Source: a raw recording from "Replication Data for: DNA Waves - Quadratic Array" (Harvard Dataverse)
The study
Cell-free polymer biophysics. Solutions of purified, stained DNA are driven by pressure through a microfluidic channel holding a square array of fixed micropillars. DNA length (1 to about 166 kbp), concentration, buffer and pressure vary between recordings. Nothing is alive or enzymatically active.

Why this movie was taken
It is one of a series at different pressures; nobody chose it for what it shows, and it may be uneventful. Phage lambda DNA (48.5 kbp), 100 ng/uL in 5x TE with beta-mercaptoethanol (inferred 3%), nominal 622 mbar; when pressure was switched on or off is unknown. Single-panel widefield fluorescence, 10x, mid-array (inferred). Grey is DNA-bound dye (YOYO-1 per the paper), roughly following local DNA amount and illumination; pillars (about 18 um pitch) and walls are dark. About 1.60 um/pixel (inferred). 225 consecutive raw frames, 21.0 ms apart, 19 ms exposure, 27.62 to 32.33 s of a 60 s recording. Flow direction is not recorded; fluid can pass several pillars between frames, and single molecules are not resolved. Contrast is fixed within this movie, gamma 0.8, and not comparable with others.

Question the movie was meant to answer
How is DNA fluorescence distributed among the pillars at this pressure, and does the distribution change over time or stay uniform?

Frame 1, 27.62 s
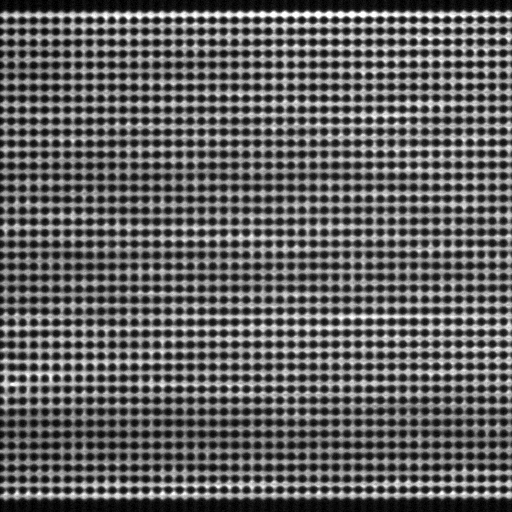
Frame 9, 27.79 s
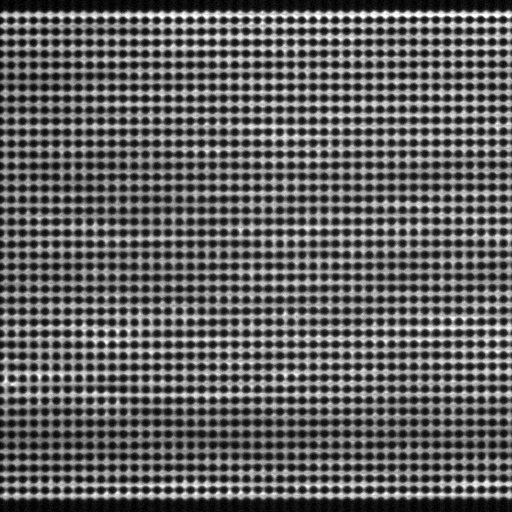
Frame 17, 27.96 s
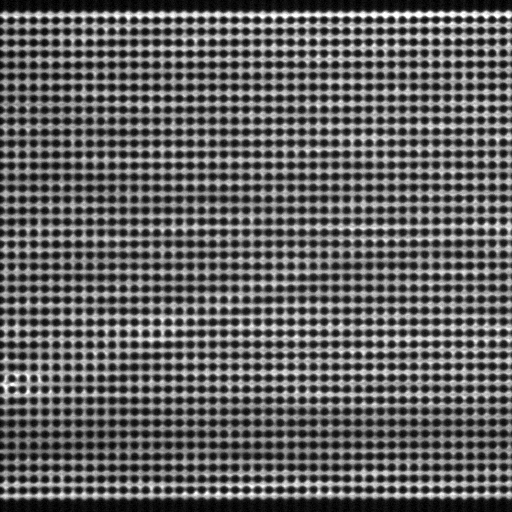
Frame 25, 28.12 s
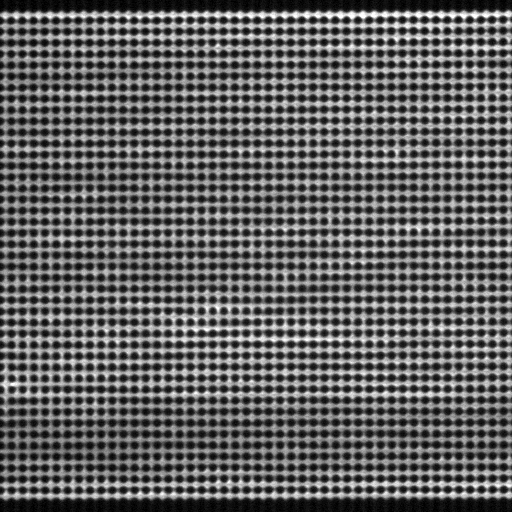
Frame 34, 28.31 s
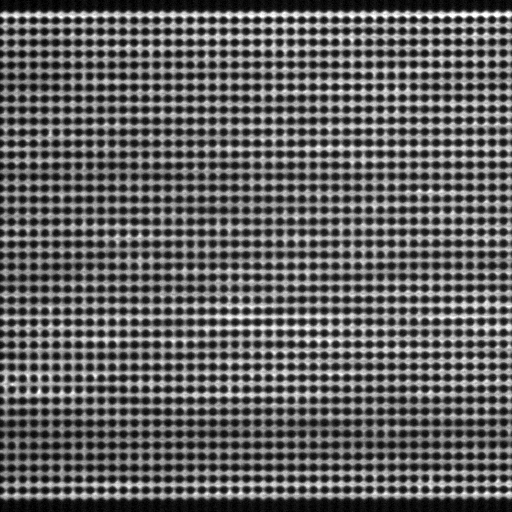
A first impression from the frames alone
Ripples of DNA-filled gaps travel upstream, against the flow. Seen (notes): filled and empty gaps alternate every 5-6 pillars and the pattern drifts toward the left edge at about 20 pillars per second (about 0.36 mm/s), while lane DNA shifts about 7 pillars per frame the other way. Carried DNA cannot do this. Inference: a filled gap may alter the flow into the gap upstream, so filling or emptying passes backward gap by gap. Caveat: a pattern of this spacing carried downstream by about one wavelength (about 5 pillars) per frame would also appear to drift slowly upstream. The 19 ms exposure would wash out most, but not all, of its contrast. The apparent wavelength is close to the fluid displacement per frame, so this alias deserves a test.

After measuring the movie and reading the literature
Gap pattern drifts upstream while wave packets go downstream
When DNA solution is pushed fast through a grid of tiny pillars, the DNA lanes swell and pinch in a checkerboard that fills each gap first from one side and then the other, and the crests of this pattern creep against the flow although its packets drift with it.

Two limits first. The source paper could not be read, and no velocity field or second acquisition rate exists, so cause is untested.

At 622 mbar DNA solution runs along lanes between rows of pillars, and the gaps between successive pillars in a row fill and empty. The first reader saw filled gaps step against the flow and feared a sampling illusion. The motion is real. The gap pattern repeats every 5.5 pillars and drifts upstream at about 18 pillars per second in 40 of 40 rows and all five parts of the movie, while lane DNA moves the other way at about 4.8 pillars per frame.

The alias test goes clearly one way. A pattern carried one wavelength per frame, simulated with the true exposure, matches itself best one wavelength downstream (0.96 at +5). The data match best at the same gap (0.79). The exposure would also need an implausibly strong true modulation. A genuine alias in the lane spectrum looks different, steep and folded.

Comparing the top and bottom of each gap shows what the filling is. DNA enters from one side and then the other in a wave 11.8 pillars long at 1.9 Hz, and gap filling is locked to it as a second harmonic. Adjacent rows are in antiphase, so lanes swell and pinch in a checkerboard. Removing neighbouring lane light leaves it intact in 39 of 39 rows, so blur did not make it; nor did averaging or excerpting, since averaged pairs and every fifth of the excerpt agree. Longer-term change cannot be judged from 4.7 s.

It recurs at 422 mbar (40 of 40 rows), is weak and disordered at 1500 mbar (28 of 40), and is absent at 26 and 41 mbar.

The reader's mechanism, filling passed backward gap by gap, fares less well: packets of the wave move downstream in 40 of 40 rows at both 622 and 422 mbar, with an estimator that recovered the sign in simulations. Estimates of that speed differ two- to three-fold, from 0.16 to 0.53 pillars per frame at 622 mbar, always downstream. I infer that disturbances couple downstream and each gap responds with a delay, so only the phase runs backward.

The nearest paper opened, PMC10893274, reports vortex pairs that collect and shed DNA, left-right switching and device-scale waves, and cites an elastic wave running upstream from one cylinder. What is left as new, against the passages read, is the upstream crest with a downstream packet, the antiphase lanes and the harmonic. The unread source paper caps that claim.

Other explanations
(1) Alias of a pattern carried about one wavelength per frame: about 2%. Simulated with the true exposure, it correlates best at +5 (0.96) or +11 (1.0) pitches; data peak at 0 (0.79 gap, 0.83 asymmetry). Exposure would leave about 23% contrast, so the measured 0.16-0.20 rms would need true rms about 0.7-0.9. The fundamental would need about 11 pitches/frame, against lanes at 4-5, with the coincidence repeated at 422 mbar. An alias would also give a group velocity near the carrying speed (5-11), not 0.1-0.7. A true alias of the carried lane pattern is visible in the lane spectrum, steep and folded. Not run: a different acquisition rate or 1-2 ms exposure; dropping frames cannot replace it.
(2) Filling or emptying signalled upstream gap by gap (the reader): about 12%. Crests do move up, but packets move down.
(3) Lane light bleeding into gaps by blur: adds amplitude at most; drift survives removing it and is absent at low pressure with the same optics.
(4) Pump or lamp oscillation: in phase everywhere, removed with the spatial mean; under 1%.
(5) Lattice/pixel moire: static, and absent at 26 and 41 mbar; under 1%.

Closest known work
Nearest opened: PMC10893274 (passages), same group, quadratic array: depleted gaps, vortex pairs that accumulate and shed DNA, left/right switching, device-scale waves; in its sparse array shedding triggers DOWNSTREAM vortices. Left as new against the passages read: upstream crests, antiphase rows, 11.8-pillar wavelength, 2k locking, downstream packets. Its kymographs run across the array.
PMC10603618 (passages): triangular pillars; vortex pairs vanish as a wave passes, about 1 Hz peak; synchronisation left open.
PMC6368571 (passages): elastic waves between two obstacles, speed from velocity cross-correlation; not an array.
PMC9611613 (passages): DNA waves limiting DLD sorting.
PMC9709659 (passages): instabilities upstream and downstream of one cylinder.
Not opened: Qin et al. 2019 J Fluid Mech, cited in PMC10893274 for an elastic wave propagating upstream from a cylinder; the nearest upstream precedent.

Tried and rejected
Carried-pattern alias (simulated, rejected). Sideways lane shift as the mode (rejected). Against or weak: (a) 1500 mbar only 28/40 rows, packet velocity unstable between row halves (0.98 against 0.12), no claim. (b) Group-velocity size: envelope 0.53/0.44, intensity envelope 0.52/0.23, ridge slope 0.27/0.17 or 0.16/0.14; sign always downstream. (c) Filter B2 biased even in simulation, not used. (d) At 422 mbar a sampling window 3.2 px off centre gives only 28/40 rows, ratio 3.15 (38/40 at 622); 1.2 px gives 40/40 in both. (e) Gap drift at 41 mbar 29/40 rows, ratio 1.13, but peak at the zero-frequency edge, no mode. (f) Throat correlation at 622 mbar has two peaks at one frame (2 and 9 pitches), so lane speed is approximate; the 1500 mbar lane fit (2.2 pitches/frame) is below the 422 value and unreliable. (g) Asymmetry and gap both contain non-mode variance (41% of asymmetry at 622). A check stopped part-way with a script error; a check returned nothing; a check had no searches left.

